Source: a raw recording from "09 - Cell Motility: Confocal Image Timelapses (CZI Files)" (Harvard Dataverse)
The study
Only the data record is available. Live cells with a constitutive red reporter were imaged hourly in hydrogels (3D culture inferred) under three conditions: Control, Stiff and CondMed (inferred: untreated, gel stiffening, conditioned medium). Each has three gels with three fields per gel, in four sessions on 17-20 May 2023. Species, cell type, gel composition, and treatment timing and dose are not stated.

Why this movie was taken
It is one field of that motility collection (Stiff, gel 1, field 1, last session). Confocal, 10x/0.30; 10 frames, 1 h apart, labelled hours 65-74 (file clocks suggest up to 1 h earlier; what hour 0 marks is unknown). Both panels show one 639 µm field, 1.07 µm/pixel. Left, grey: red reporter, maximum projection of 27 planes (nominal step 5.67 µm), so depth is lost. Right: the same signal in red over one middle brightfield plane, used by the authors to track gel drift. Fluorescence is smoothed, gamma 0.65, and the brightest parts saturate. Drift in xy and focus is uncorrected: whole-field motion is gel or stage drift, and cells can brighten or fade by changing depth. Lack of red does not mean lack of reporter. Large round outlines are unidentified.

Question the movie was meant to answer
Do the labelled cells move or change shape within the gel over these hours, beyond any shared drift?

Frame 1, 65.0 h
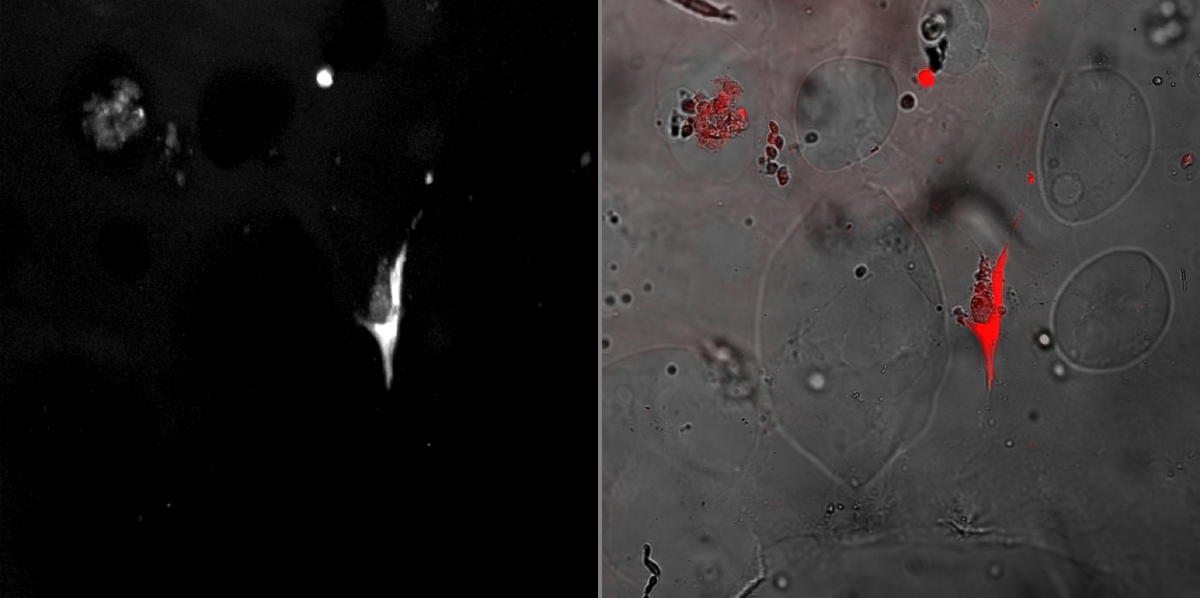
These cells are embedded in a hydrogel and express a constitutive red reporter, so the signal shows where a cell body is and how far it extends, not the activity of any pathway. In other 3D matrices, elongated cells extend processes by actin polymerisation, grip the matrix through adhesions and pull with actomyosin. To advance they must squeeze through the network or degrade it, and stiffening can support traction while also confining them. This field, from the Stiff condition, asks whether labelled cells still move or remodel late in culture, beyond gel drift.

At 65 h, one cell is clearly spread and polarised: its bright body sends a long arm one way, a tapering tail the other and a short side spike, spanning roughly 160 µm. That shape implies attachment and cytoskeletal tension, but one frame cannot show migration. A dimmer granular mass lies against it, and similar grainy clusters sit elsewhere; these could be debris, dying cells or loose aggregates. A compact, bright, round body about 18 µm across is probably a rounded cell, whether unspread, dividing or dying. The large round outlines coincide partly with darker regions in the reporter channel, so they may be volumes that exclude the faint background fluorescence, though their identity is unknown.

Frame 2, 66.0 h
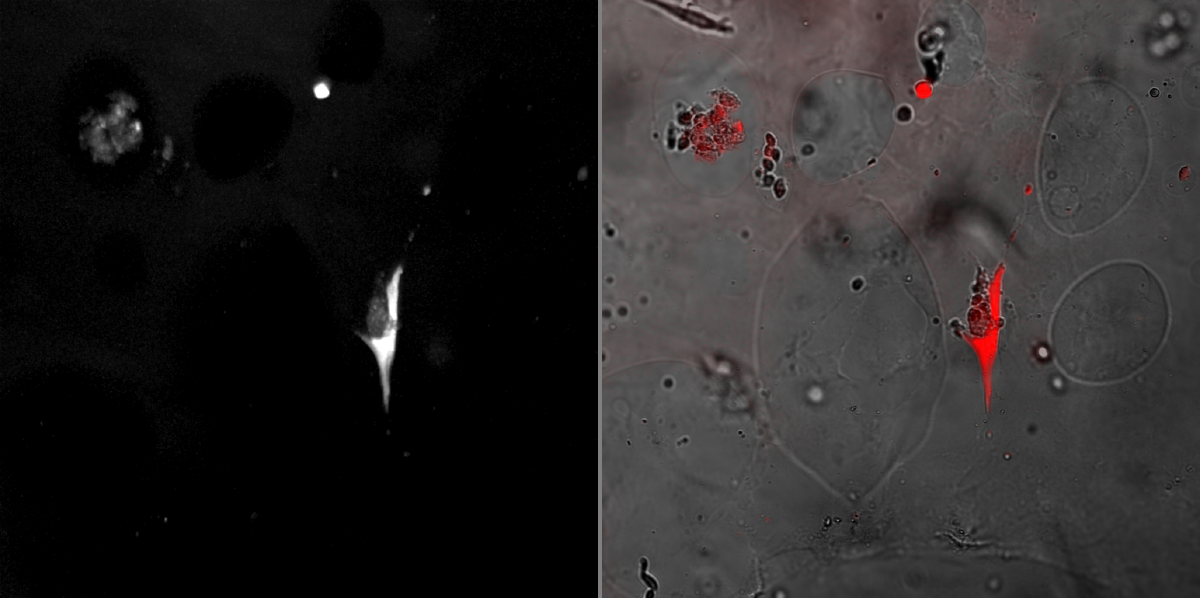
The spread cell appears to remodel its two ends, but a change of imaged depth probably explains most of this, and its body makes no advance through the gel. The gel, round cell, granular masses and outlines all shift together by about 14 µm. Against that shift, the reporter-visible tip of the tapering process lies roughly 11 µm further out, and the tip of the opposite arm roughly 9 µm further in. In brightfield, however, a faint process already reached about as far at 65 h, and the shoulder of the cell keeps its place.

Two beads beyond the tapering tip become reporter-positive this hour, although brightfield shows matching bodies in the same places at 65 h. The beads beyond the arm fade instead, while a beaded thread there persists in brightfield. A cell lying obliquely in the gel would look like this if the imaged slab shifted, bringing one end further in and leaving the other. Actin-driven extension and actomyosin-driven withdrawal could add a smaller part, but neither is labelled and the two ends cannot be separated from the depth change. The round cell shows no independent movement.

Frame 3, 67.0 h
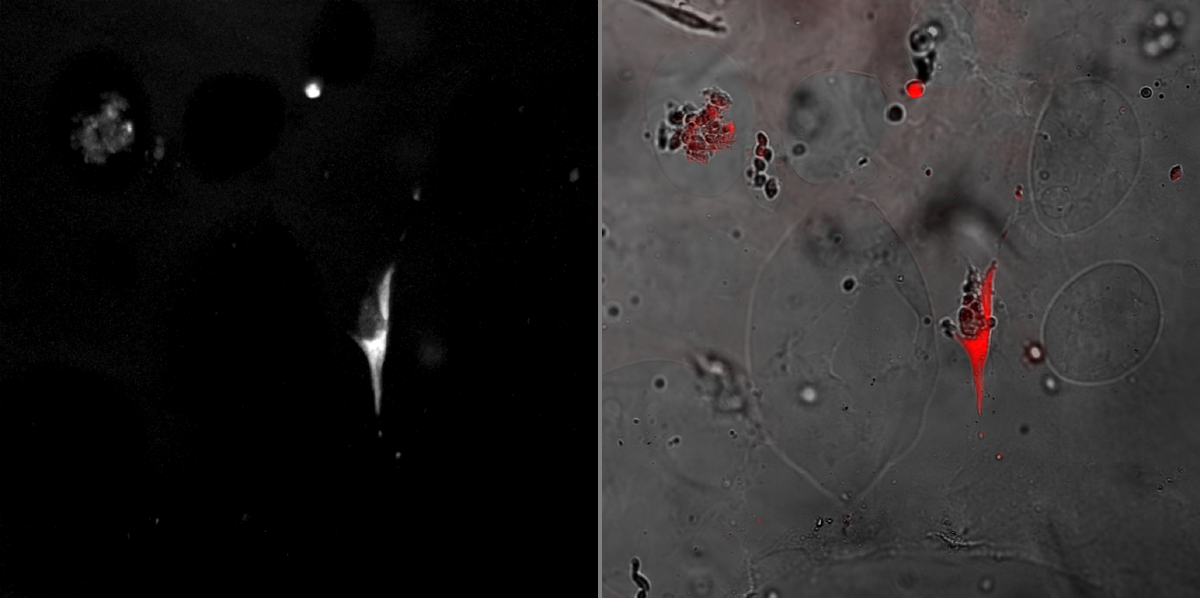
The spread cell holds still in the gel, keeping its long arm, tapering process and side spike. The round cell, the granular masses and the cell itself all shift by the same roughly 9 µm. Once that is removed, the tapering tip gains at most 2-3 µm and the arm tip does not measurably withdraw further. The previous hour's apparent changes have neither continued nor reversed, so there is no sign that the tapering process leads migration. Balanced adhesion and cortical tension could hold such a shape, as could confinement, but neither force nor stiffness is measured here.

The reporter does not simply fade everywhere. The arm, round cell and granular mass dim, whereas a bead beyond the tapering tip and a blurred round body beside the cell brighten. Bleaching or lost expression would not brighten some structures; a continuing shift of the imaged depth would. The round cell has now stayed compact across three frames without dividing, making an ordinary mitosis less likely; it could be unspread or dying.

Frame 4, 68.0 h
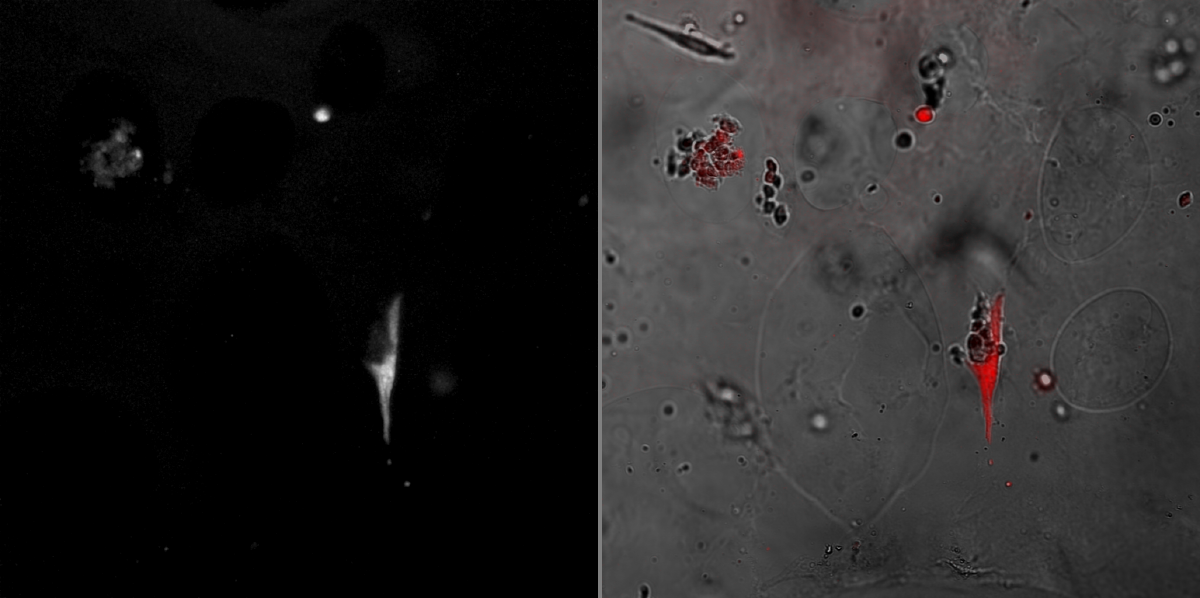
The spread cell holds its polarised shape for a second hour and makes no net advance. Everything in the field shifts by about 30 µm, the largest drift so far, and the cell moves with it. The reporter outline stays near 155-160 µm, and the beads just beyond the tapering process keep their spacing from it. In brightfield the cell, the round cell and the large granular mass share one shift to within about 1 µm, so nothing suggests that the gel deforms locally.

The arm loses nearly half its displayed brightness and its visible tip recedes about 5 µm, while the side spike looks blunter. Brightfield still shows the cell's shoulder running out toward the small clump at the spike, and the arm's edge barely changes. Loss of faint signal as these parts leave the imaged depth is therefore likelier than withdrawal, especially as the blurred round body nearby brightens again. A stable shape fits sustained adhesion with protrusion and contraction in balance, or confinement by the gel; neither can be tested here.

Drift also brings a spindle-shaped body at the field edge fully into brightfield view. It is probably another spread cell, with no detectable reporter signal. The round cell remains compact.

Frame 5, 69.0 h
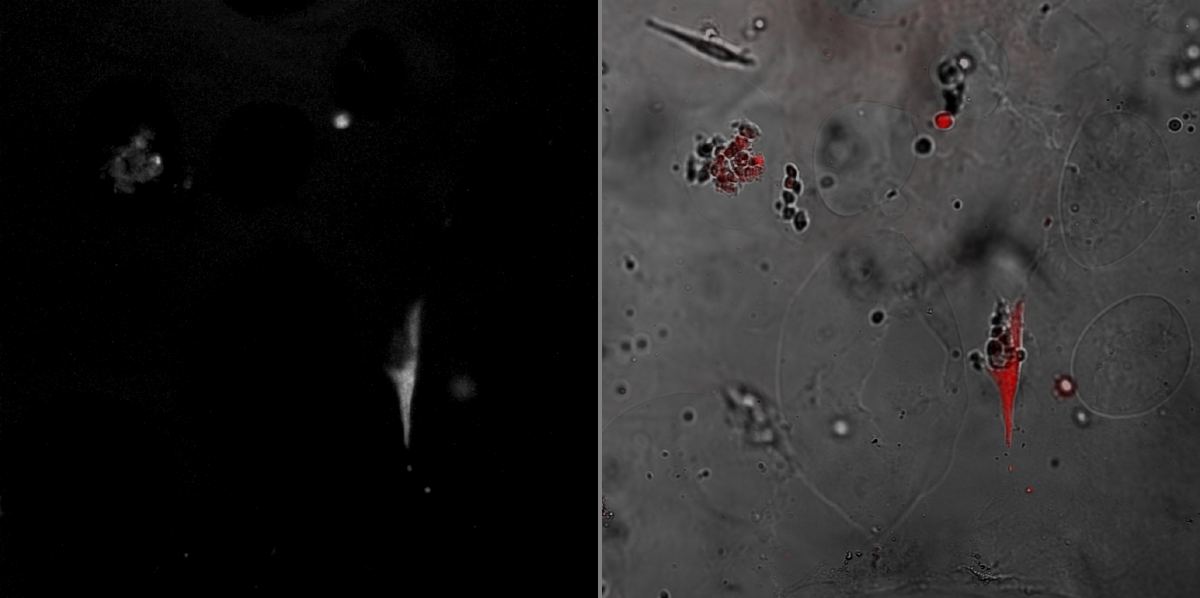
The spread cell makes no net advance for a third interval and holds its polarised form. Nothing has followed the apparent reshaping between 65 and 66 h, which fits an optical change better than the start of migration. The round cell, granular masses, large outlines and spread cell all shift together by roughly 22 µm. With that removed, both of the cell's tips stay within about 2 µm of their previous positions, and the beads beyond the tapering process keep their spacing.

The side spike also persists, so its possible shortening last hour has not continued. The arm is fainter and softer-edged, which a small depth change could explain without retraction.

Holding this shape probably requires continued attachment, but stable adhesion, confinement and low protrusive activity would look the same at hourly sampling. The spindle-shaped body without detectable reporter likewise keeps its length and moves with the gel. The round cell neither spreads nor divides.

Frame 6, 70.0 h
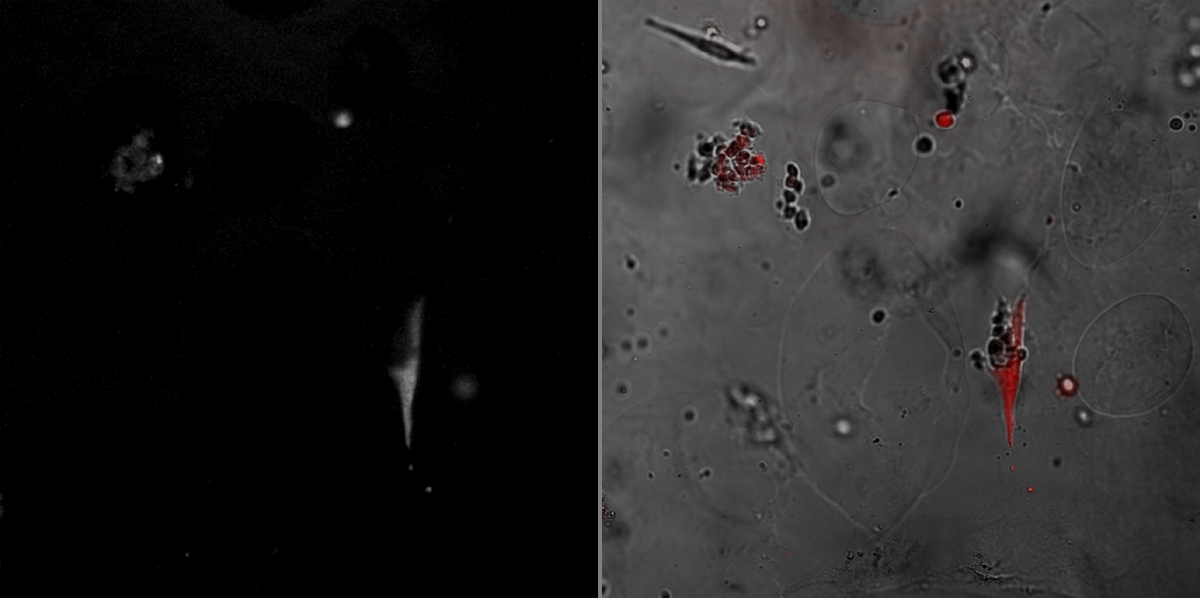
The spread cell keeps its polarised shape and position in the gel. Shared drift is only about 1-2 µm this hour, so this is the cleanest interval so far for separating cell movement from gel movement. Both the arm tip and the tapering tip stay within about 2 µm of their places, and the beads beyond the tapering process keep their spacing. Any net protrusion at either end is therefore below what these images resolve, although a process could extend and retract between hourly frames.

The cell's arm, the round body and the granular mass dim further, but the blurred round body beside the cell brightens again. Bleaching alone cannot give both, so a slow change of imaged depth remains the likelier cause, and neither change reports altered expression. The spindle-shaped body holds still and the round cell stays compact.

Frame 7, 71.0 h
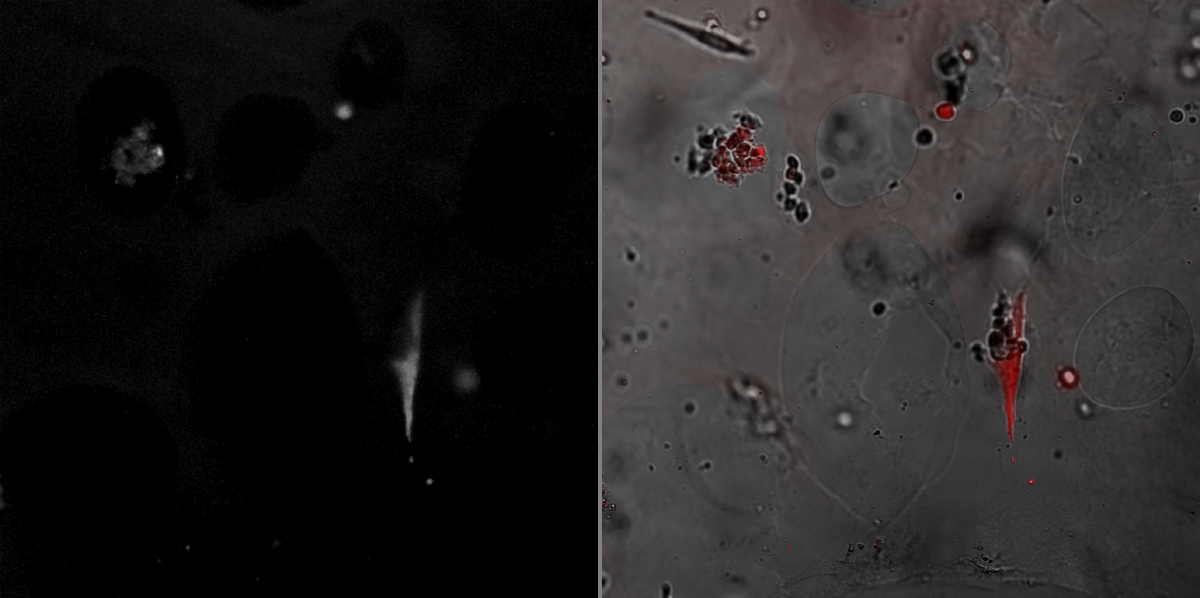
The spread cell stays anchored in shape and position. The round cell, the granular masses and the beads beyond the tapering process all shift together by about 8-9 µm. Both of the cell's tips follow to within about 2 µm, and its side spike persists, so neither end shows protrusion or withdrawal at this sampling. The spindle-shaped body and the compact round cell also just move with the gel.

Faint fluorescence around the cells has returned toward the level seen at 65-66 h, after fading through 70 h, and the granular mass is slightly brighter. Bleaching cannot reverse like this, so depth or illumination probably explains at least part of the earlier dimming. The stronger background again outlines several dark rounded volumes, some matching the large outlines, which supports my idea that they exclude fluorescent material. One surrounds the large granular mass in projection. They could be gel domains or fluid-filled pockets, but whether any cell lies inside one cannot be told.

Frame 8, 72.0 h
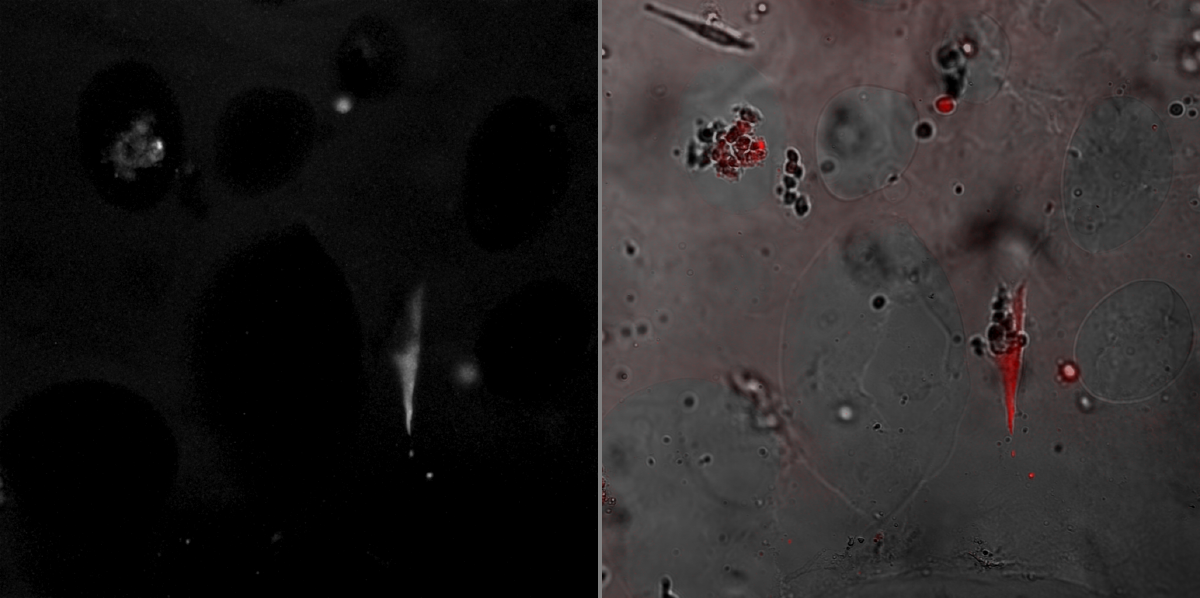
The spread cell remains anchored and polarised, with no resolvable advance for another hour. The round cell, granular mass and beads all shift by about 7 µm, and the cell's arm tip, side spike and tapering tip shift with them to within about 2 µm. The spindle-shaped body also moves only with the gel, and the round cell stays compact.

The surroundings change more: background fluorescence rises again, now above its level at 65 h, and more of the large outlines resolve as dark volumes. The far end of the tapering process and the beads beyond it brighten too, while the arm and the body hardly change, so the gain is uneven along the cell. A Control field from the same session shows the same rise at the same hour, so its cause is probably shared, such as imaging depth, illumination or the medium, rather than anything this cell or gel released. Because this is a maximum projection, the dark volumes must span whatever depth holds the background, which makes them substantial domains. The spread cell lies between two of them in projection, and their borders might confine it, though its depth is unknown.

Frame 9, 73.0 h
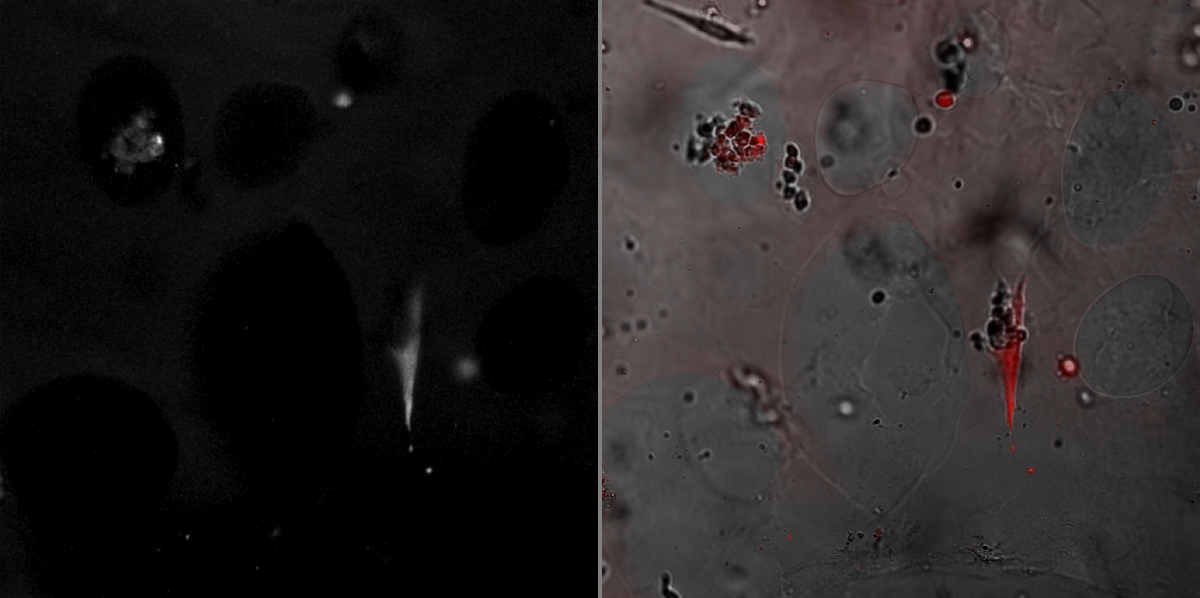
The spread cell stays anchored and polarised for another hour. The round cell, granular masses and beads all shift together by about 5-6 µm, and both of the cell's tips match them to within about 2 µm. Hourly frames cannot exclude protrusions that extend and retract in between.

The large granular mass looks less like fine debris than I first suggested: in brightfield it shows packed, rounded units roughly 12-17 µm across, many overlapping reporter signal. They are probably aggregated cells or their remains. They keep their arrangement, as does the small chain nearby, so none visibly spreads or leaves. The chain is nearly free of signal now but carried reporter at 65 h, so its dimness does not make it unlabelled. Rounded living cells and dead ones would look alike here. The spindle-shaped body and round cell also stay unchanged. The background and its dark volumes persist without another clear rise, so steady accumulation of fluorescent material gains no support.

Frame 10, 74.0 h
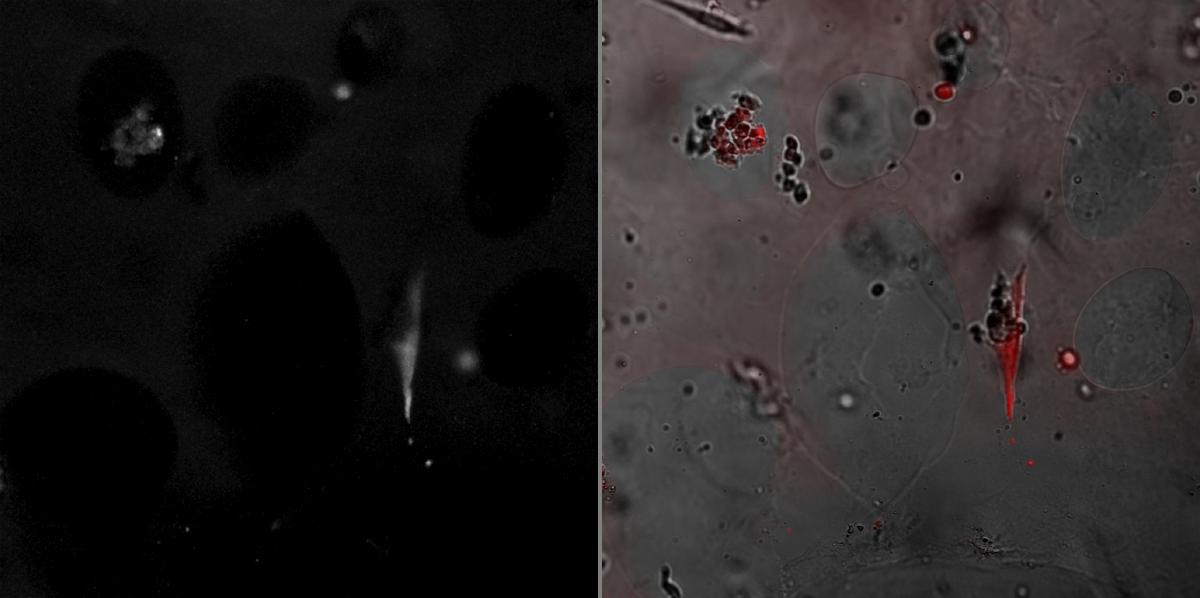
The spread cell ends the sequence still anchored and polarised. The round cell, granular masses and beads shift together by about 8 µm, and the tapering tip matches them. The faint arm looks slightly brighter, and its tip gains nothing or up to about 3 µm depending on where its faint edge is drawn. The brightfield outline shows no matching advance, so more of a faint arm becoming detectable explains this at least as well as weak actin-driven probing.

The granular masses keep their packing, the spindle-shaped body only drifts, and the round cell has neither spread nor divided in nine hours, so it is probably quiescent, poorly attached or dead.

The labelled cells show no sustained migration beyond drift, and the apparent reshaping at 65-66 h is probably mostly a change of imaged depth. Firm adhesion, confinement by the gel or low motility could each explain the stillness. Spread cells in two Control fields from the same session also stay in place, so nothing here ties it to stiffening.

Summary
A cell embedded in a 3D gel typically moves by extending actin-driven processes, gripping the matrix, pulling with actomyosin and releasing its rear. In this field, one reporter-positive cell, spread over about 155-160 µm, keeps its polarised form from 65 to 74 h and drifts with its neighbourhood. Between 65 and 66 h its tapering process seems to extend about 11 µm and its opposite arm to withdraw about 9 µm. Brightfield does not bear out a matching extension: a faint process already reached that far at 65 h, and the body keeps its place. Over later hours the arm fades while beads and a blurred round body near the cell brighten, so the imaged depth probably shifted along a tilted cell. The side spike also fades in the reporter, but its edge stays visible in brightfield.

A spindle-shaped cell with no detectable reporter signal, a compact round cell and the packed aggregates show no independent movement. Background fluorescence outlines dark rounded volumes at 65-66 h, fades by 70 h and returns at 71-72 h; fields from the same session, including Control, do the same, so the cause is probably shared imaging or medium. The cell's long stillness was not explained by any measurement; firm adhesion, confinement and low motility all fit.

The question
Partly answered. No labelled cell migrates measurably beyond shared drift of up to about 30 µm per hour: from 67 h the tapering tip keeps its spacing from the beads beyond it, and the round cell and aggregates move only with the gel. The spread cell may have changed shape between 65 and 66 h, but a depth change probably accounts for most of it. Movement in depth is lost in the projection, and hourly sampling misses short protrusions. Spread cells in two Control fields of the same session also stay in place, so this stillness is not evidence of an effect of stiffening; a few cells cannot show what stiffening does.

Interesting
1. The largest aggregate lies within a dark volume in projection, while the spread cell and the spindle lie outside the clearest ones (72, 74 h). The volumes could be gel domains or fluid pockets offering less adhesion. The overlap is clear, but depth and any general rule are uncertain. Z-stacks with labelled gel, fluorescent dextran and local stiffness mapping would test this.

2. The two ends of the spread cell change brightness differently: the arm and side spike fade early, while the tapering end stays brighter and gains at 71-72 h. The cell probably lies obliquely in the gel, so its length in projection underestimates its true length. Confidence is moderate. The original z-stack, with a membrane marker imaged every few minutes, would separate tilt from retraction.

3. Beads lie beyond both ends of the cell: beyond the arm at 65-67 h, and beyond the tapering tip from 66 h in the reporter, with matching bodies in brightfield at 65 h. They could be membrane left on the matrix or unrelated debris; in other migrating cells, vesicles form on retraction fibres (PMC11473597). Confidence is low. Higher-resolution membrane imaging could show whether they form from retracting processes.

